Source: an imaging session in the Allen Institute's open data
# Motor cortex cells that mark the end of a drink, in a mouse that did not learn to earn it

Three cells in this patch of mouse motor cortex fired when licking stopped. The mouse set the length of each drink itself, and after each of the seven shortest drinks, whose ends were best in view, these cells came on within half a second of the last lick. They closed a procession that began with a cell that followed the approaching spout and continued through six cells that fired during drinking. Three other cells then stayed quiet for tens of seconds.

This orderly activity surrounded a failure. The mouse could earn water only by activating one chosen neuron, and that neuron burst less than half as often during the task as it had at rest. Its resting activity would have earned about twice as many rewards.

## The circuit and the experiment

Layer 2/3 of primary motor cortex contains excitatory neurons that combine sensory and thalamic input with input from one another, and pass the result to the deeper layers that send commands out of cortex. A brain-computer interface gives one of these cells, the conditioned neuron, a direct effect on the world.

Here a head-fixed male mouse, about four months old, expressed the slow calcium indicator GCaMP6s in excitatory neurons. A two-photon microscope followed 23 hand-picked regions, 125 µm deep, about 19 times a second. I call them cells, although one behaved more like the surrounding mesh of fibres. Activity is given as ΔF/F, the rise in fluorescence over baseline, where 1 means a doubling. A burst is a transient that exceeds 1 and probably reflects several spikes.

After about four minutes of rest and a short further baseline, the mouse completed 69 trials in 16.5 minutes. On each, a tone sounded and the conditioned neuron's fluorescence stepped a water spout toward the mouth. Nine steps, about 6 mm, within 10 seconds let a lick release water. Only licks that touched the spout were registered. Fifteen trials ended in water, five in dry licks at a spout that had not come close enough in time, and 49 with no lick contact.

Unusually, every trial ended with a pulse of blue light, typically 2.4 seconds long, during which imaging was blanked. The mouse had received a virus injection, but the records identify neither the virus nor the purpose of the light. Imaging therefore stopped about two seconds after each reward and became usable again a few seconds later. Three quarters of the task could be measured.

## An ordered sequence surrounds each drink

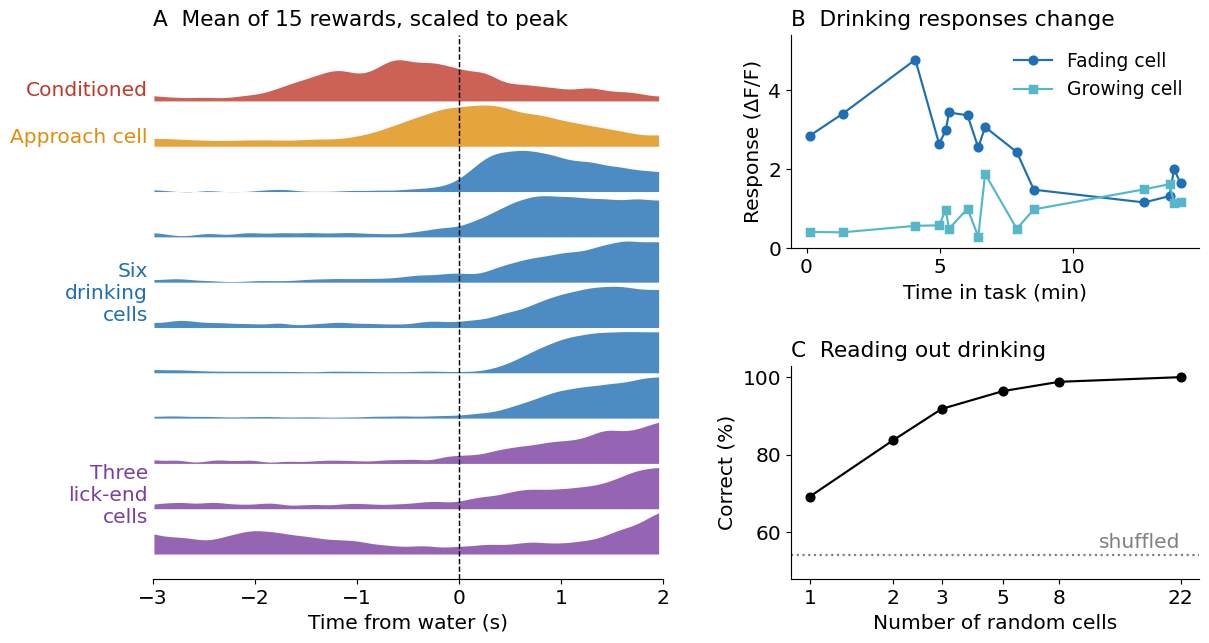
Eleven of the 23 cells were strongly active around reward, and they came on in order (panel A). The conditioned neuron reached half of its average peak about 1.5 seconds before water, as it had to, since it moved the spout. A second cell, which I call the approach cell, followed at 0.5 seconds before water. Six drinking cells came next: one at 0.1 seconds after water, one at 0.3 seconds and four between 0.6 and 0.8 seconds. Three late cells were still climbing at two seconds. The order repeated between odd and even rewards (rank correlation 0.89), although neighbouring cells could swap places.

The drinking cells were strong and dependable. Their average peaks ranged from 1.1 to 3.9 ΔF/F, and on all 15 rewards four of them exceeded the top 1% of their activity in lick-free trials. Otherwise they were nearly silent. Together the six produced five bursts at rest and 99 in the task. Of those 99, 90% fell in the roughly ten seconds from the start of a licking bout, periods that made up 19% of the measured time.

Brain movement and background glow are poor explanations for this. The sampled sideways shifts during drinking stayed within about 1.3 µm, and six unresponsive regions rose by only 0.06 to 0.20 ΔF/F. A shared artefact would also not give each cell its own start time.

These cells probably receive signals about different parts of drinking, such as tongue and jaw movement, water in the mouth and the accompanying posture. Only one dry bout occurred in full view, and it hints at a division. The two strongest drinking cells reached 0.4 and 0.15, against about 2.5 with water, while a third responded as usual. That bout had only six licks, so less vigorous movement could explain the difference as well as missing water could.

## Three cells follow the last lick

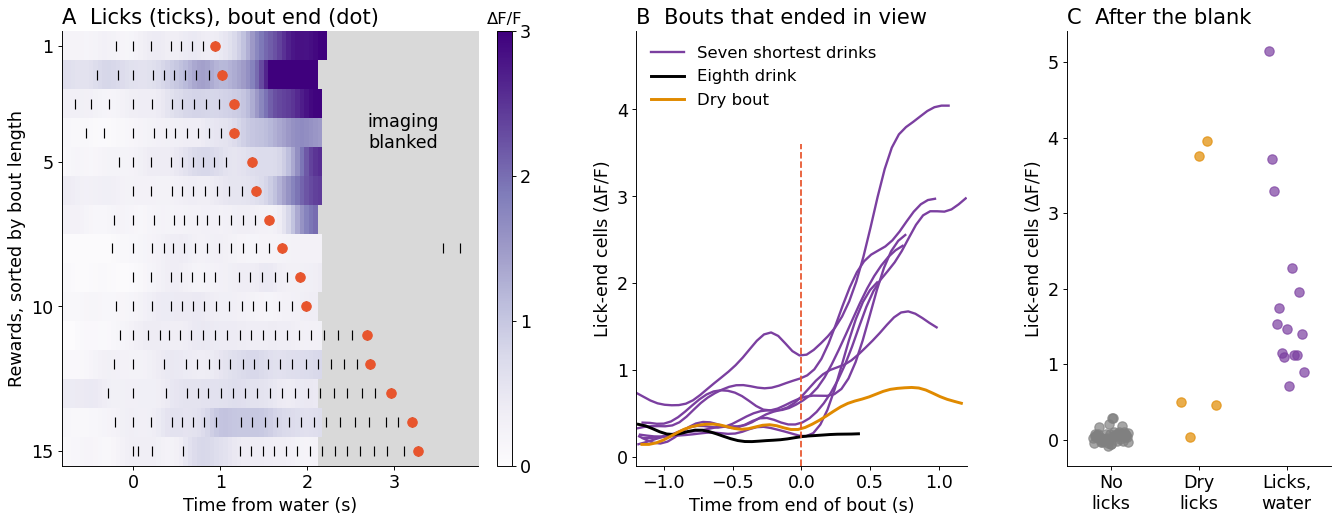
In the average, the three late cells look like a slow response to reward. Single drinks show otherwise. The mouse licked about seven times a second and stopped anywhere from 0.9 to 3.3 seconds after the water arrived. In the seven shortest bouts, which ended well before imaging was blanked, the three cells averaged 2.1 ΔF/F at the end of the visible period. In the eight longer bouts they averaged 0.4 at the same moment (panel A). Each of the three showed this contrast, and the background-like regions did not.

In all seven short bouts their combined signal rose sharply (panel B). It typically began to climb about 0.15 seconds after the last lick, and had gained 0.8 ΔF/F by 0.24 to 0.44 seconds, with a median of 0.35. That moment varied by only 0.07 seconds (standard deviation) relative to the last lick, against 0.24 seconds relative to water. When licking lasted longer, the cells waited correspondingly longer, with a slope of 1.02 ± 0.15.

Not every stop had this effect. After the eighth-shortest drink the cells stayed flat for the 0.4 seconds that remained in view. That was the only drink after which the mouse licked again, two seconds later, so it may not have finished. After the one dry bout in full view they rose by just 0.4.

The remaining drinks ended too late to watch, but they left evidence. Across the blank in the longer bouts, these lick-end cells rose from 0.4 to 2.3 ΔF/F, while the drinking cells fell from 2.4 to 1.3. When imaging resumed, the lick-end cells were brighter after every one of the 15 rewards than after any of the 49 lick-free trials (panel C). The blue light came on every trial, so it cannot alone have caused this. Two of the five dry bouts also left all three cells active, as strongly as a drink did, and two more raised just one cell. Water was therefore not required, although dry licking was a less reliable trigger.

Because their main rise follows the last lick, these cells probably do not give the command to stop, although the indicator's lag makes the margin small. In the cerebellum, by contrast, Purkinje cells begin ramping hundreds of milliseconds before a licking bout ends (Gaffield and colleagues, 2022, eLife). Motor cortex activity locked to the end of drinking has also been noted in other mice doing this task (Daie and colleagues, 2026, bioRxiv preprint).

My guess is that the cortical cells belong to whatever the mouse does next, such as swallowing, wiping its mouth or shifting its forelimbs. They might instead rebound from inhibition that lasts as long as licking. The action account is slightly favoured by their partial independence from licking. Twenty of their 75 bursts in the task, all from two of the cells, came more than ten seconds after the last lick, and one cell burst four times at rest.

## Three other cells stay quiet long after licking

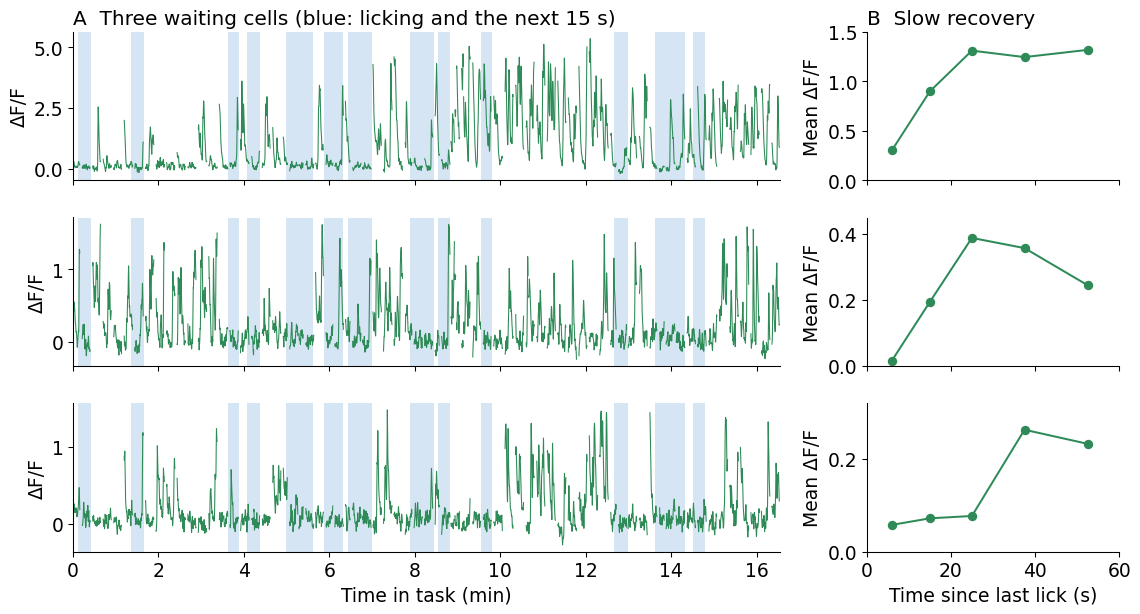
Three cells had the opposite preference, firing during the long stretches in which the mouse gained nothing. More than 30 seconds after the last lick, these waiting cells burst 10.4, 4.3 and 3.3 times a minute. Between 2 and 15 seconds after it, they burst 3.7, 0.9 and 0.3 times a minute. The drop in each cell's mean activity was larger than expected from shifting its trace in time (p < 0.001), and it appeared in both halves of the session. Just before a bout that ended a long wait, the cells still had at least three quarters of their usual activity, so the quiet mainly followed licking.

Two of the cells recovered in about 20 to 30 seconds, and the third took 30 to 45 seconds (panel B). A drink lasting two seconds thus left a mark that outlived the next tone, the next movement of the spout and often the whole next trial. The indicator cannot account for this, since its transients fell by half in about a second.

The most active waiting cell also changed slowly. It burst about 14 times a minute at rest, dropped to 4 in the first third of the task, and climbed back to 11 in the last third.

A lasting change in arousal or posture after licking, perhaps acting through local inhibitory neurons, is a plausible cause. On that reading, the slow return of the most active cell reflects a mouse settling back toward rest. This remains a guess, because neither pupil nor body movement was available. It does show that successive trials began in different cortical states, depending on how recently the mouse had licked.

## The conditioned neuron grew quieter when it mattered

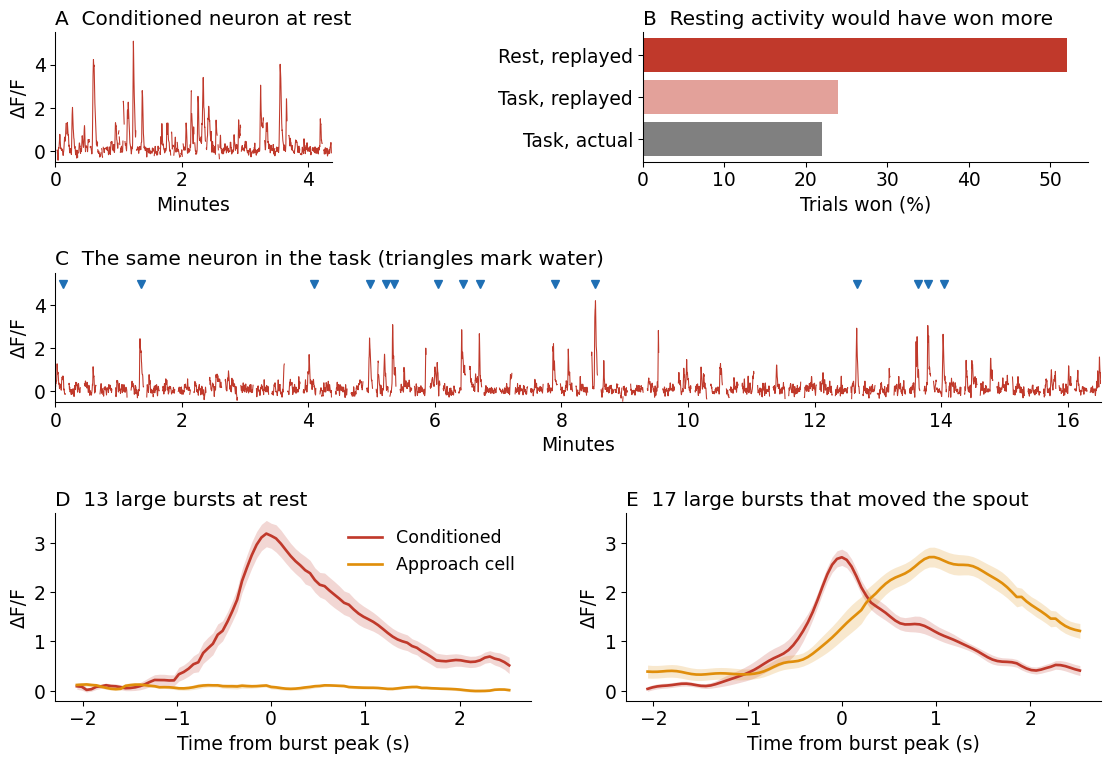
Mice usually learn this task within minutes. Across 78 sessions in ten mice, the conditioned neuron's activity rose 2.2-fold by the fortieth trial, and success rose with it (Daie and colleagues, 2026).

This neuron showed no such growth. Its activity was unrelated to trial number (rank correlation 0.03), and the three thirds of the session yielded six, five and four rewards. A promising run of eight rewards in 17 trials was followed by 16 straight failures. Shuffled outcomes produced an equally good run about one time in ten, so it may have been luck.

The neuron had burst 6.4 times a minute at rest and about 10 times a minute in the short baseline just before the task. In the task it managed 2.9, and it was already that quiet in the first two minutes (panels A and C). Played through an approximation of the rule that moved the spout, its four minutes of resting activity would have won roughly half of trials (52%), even after allowing for its brighter baseline at rest. Its task activity, treated the same way, won 24%, close to the real 22% (panel B).

The cell remained capable of large bursts, reaching 4.2 ΔF/F in the task against 5.1 at rest, so it had not simply slipped out of focus. Nor was it alone: the three other cells most active at rest also slowed. The task may have brought a state that recruited a different set of neurons. Choosing a cell because it was lively at rest would also favour a later decline by chance.

The feedback may have made matters worse. The neuron's baseline dimmed by a fifth between rest and task while the threshold for moving the spout stayed put, so the spout became harder to move. About 29% of spout steps came when the neuron showed no appreciable transient, apparently because brief measurement noise crossed the threshold. Rewards were rare, and some of the spout's movement taught nothing about the cell.

The blue light is another possible obstacle to learning, and there were no light-free trials to test it. The neuron stayed active through a minute of similar blanked intervals in the short baseline, which argues against immediate silencing. It then showed no burst in that baseline's last half minute, so its decline may have begun before the task, and a cumulative effect of light remains possible.

## One cell follows the conditioned neuron in the task but not at rest

The approach cell looks at first like a synaptic partner of the conditioned neuron. After 17 large bursts that moved the spout, it averaged 2.2 ΔF/F and peaked one second after the conditioned neuron (panel E above). Yet after 13 large bursts at rest, which were at least as big, it averaged 0.06 (panel D). The correlation between the two cells went from −0.05 at rest to 0.47 in the task.

The approach cell never burst at rest and burst 67 times in the task. Of those bursts, 82% came in the 1.5 seconds after a spout step, against 34% of randomly chosen moments. Isolated steps barely moved it, but six quick volleys of steps on trials without lick contact raised it from 0.5 to 1.6. It also responded modestly at the start of trials, when the tone sounded and the spout returned. On one occasion the conditioned neuron gave a large burst between trials and moved nothing, and the approach cell stayed silent.

The link between these neurons therefore probably runs through the outside world. One cell moves the spout, the mouse senses it and prepares to drink, and the other cell fires. The approach cell's activity also went with small brain displacements (correlation 0.38), as expected if the mouse was moving. Whether it signals sensation or preparation is unresolved, and since it was silent throughout rest, a local connection that works only during the task cannot be excluded. A correlation that appears under an interface is thus weak evidence for a new synapse.

## Some drinking responses fade while another grows

Although the conditioned neuron did not change with practice, some drinking cells did (first figure, panel B). From the first five rewards to the last five, one fell from 3.3 to 1.5 ΔF/F (rank correlation with time −0.76, p = 0.001). Another rose from 0.6 to 1.3 (0.68, p = 0.005). A third halved (−0.66, p = 0.007). The average of all six was 1.9 at both ends of the session, but this was not a steady total. Two of the last five drinks gave about 2.9, and the other three were the weakest of the session, at about 1.3.

Bleaching is an unlikely cause, because these three cells' baselines dimmed alike, by about a tenth, while their responses moved in opposite directions. The estimated focal depth differed by less than a micrometre between start and end, and the trends survived allowance for bout length.

Excitatory neurons in motor cortex are known to habituate to reward over days of conditioning (Lee and colleagues, 2022, eLife). The change here took minutes and went in both directions. Declining thirst or a gradual change in how the mouse drank could shift the balance of inputs in this way. Fifteen rewards cannot distinguish that from plasticity.

## Activity is sparse, but a few cells suffice to detect drinking

Most cells were quiet most of the time. The median cell burst 1.5 times a minute during the task. Across 535 bursts, the median peak was 2.1 ΔF/F, one in ten exceeded 4.7, and the largest reached 11.4. A typical burst fell to half its height in 1.1 seconds. Away from licking, on average one of the 23 cells was above burst level at any moment. One to two seconds after water, six were.

This contrast made drinking easy to read out, even without the conditioned neuron (first figure, panel C). From a quarter of a second of activity in held-out trials, one randomly chosen cell distinguished drinking from lick-free periods with 69% accuracy. Three cells reached 92%, five reached 96% and eight reached 99%, against 54% with shuffled labels. The best single cells reached 98% alone.

Telling the stage of the drink took more cells. Within the three seconds around water, all 23 together gave the time with a mean error of 0.2 seconds, and five random cells with an error of 0.4 seconds, against 0.75 for the best blind guess. Many cells share the message that drinking is under way, while their staggered onsets carry its progress. Since the experimenter picked these cells, the proportions probably overstate how responsive layer 2/3 is as a whole.

## What this session suggests

In this one mouse, a small group of superficial motor cortex neurons divided a simple act into approach, drinking, stopping and a long aftermath. Ten cells were active in the seconds after a successful burst of the conditioned neuron, yet that burst became no more likely. Strong activity around reward thus coexisted with no learning, although there were only 15 rewards and each was followed by light of unknown effect.

The lick-end cells also suggest how to read sequences in motor cortex. Averaged on the time of water, they resemble the last link of an internally timed chain. On single trials they waited for the animal to finish. At least that part of the sequence keeps time with behaviour.

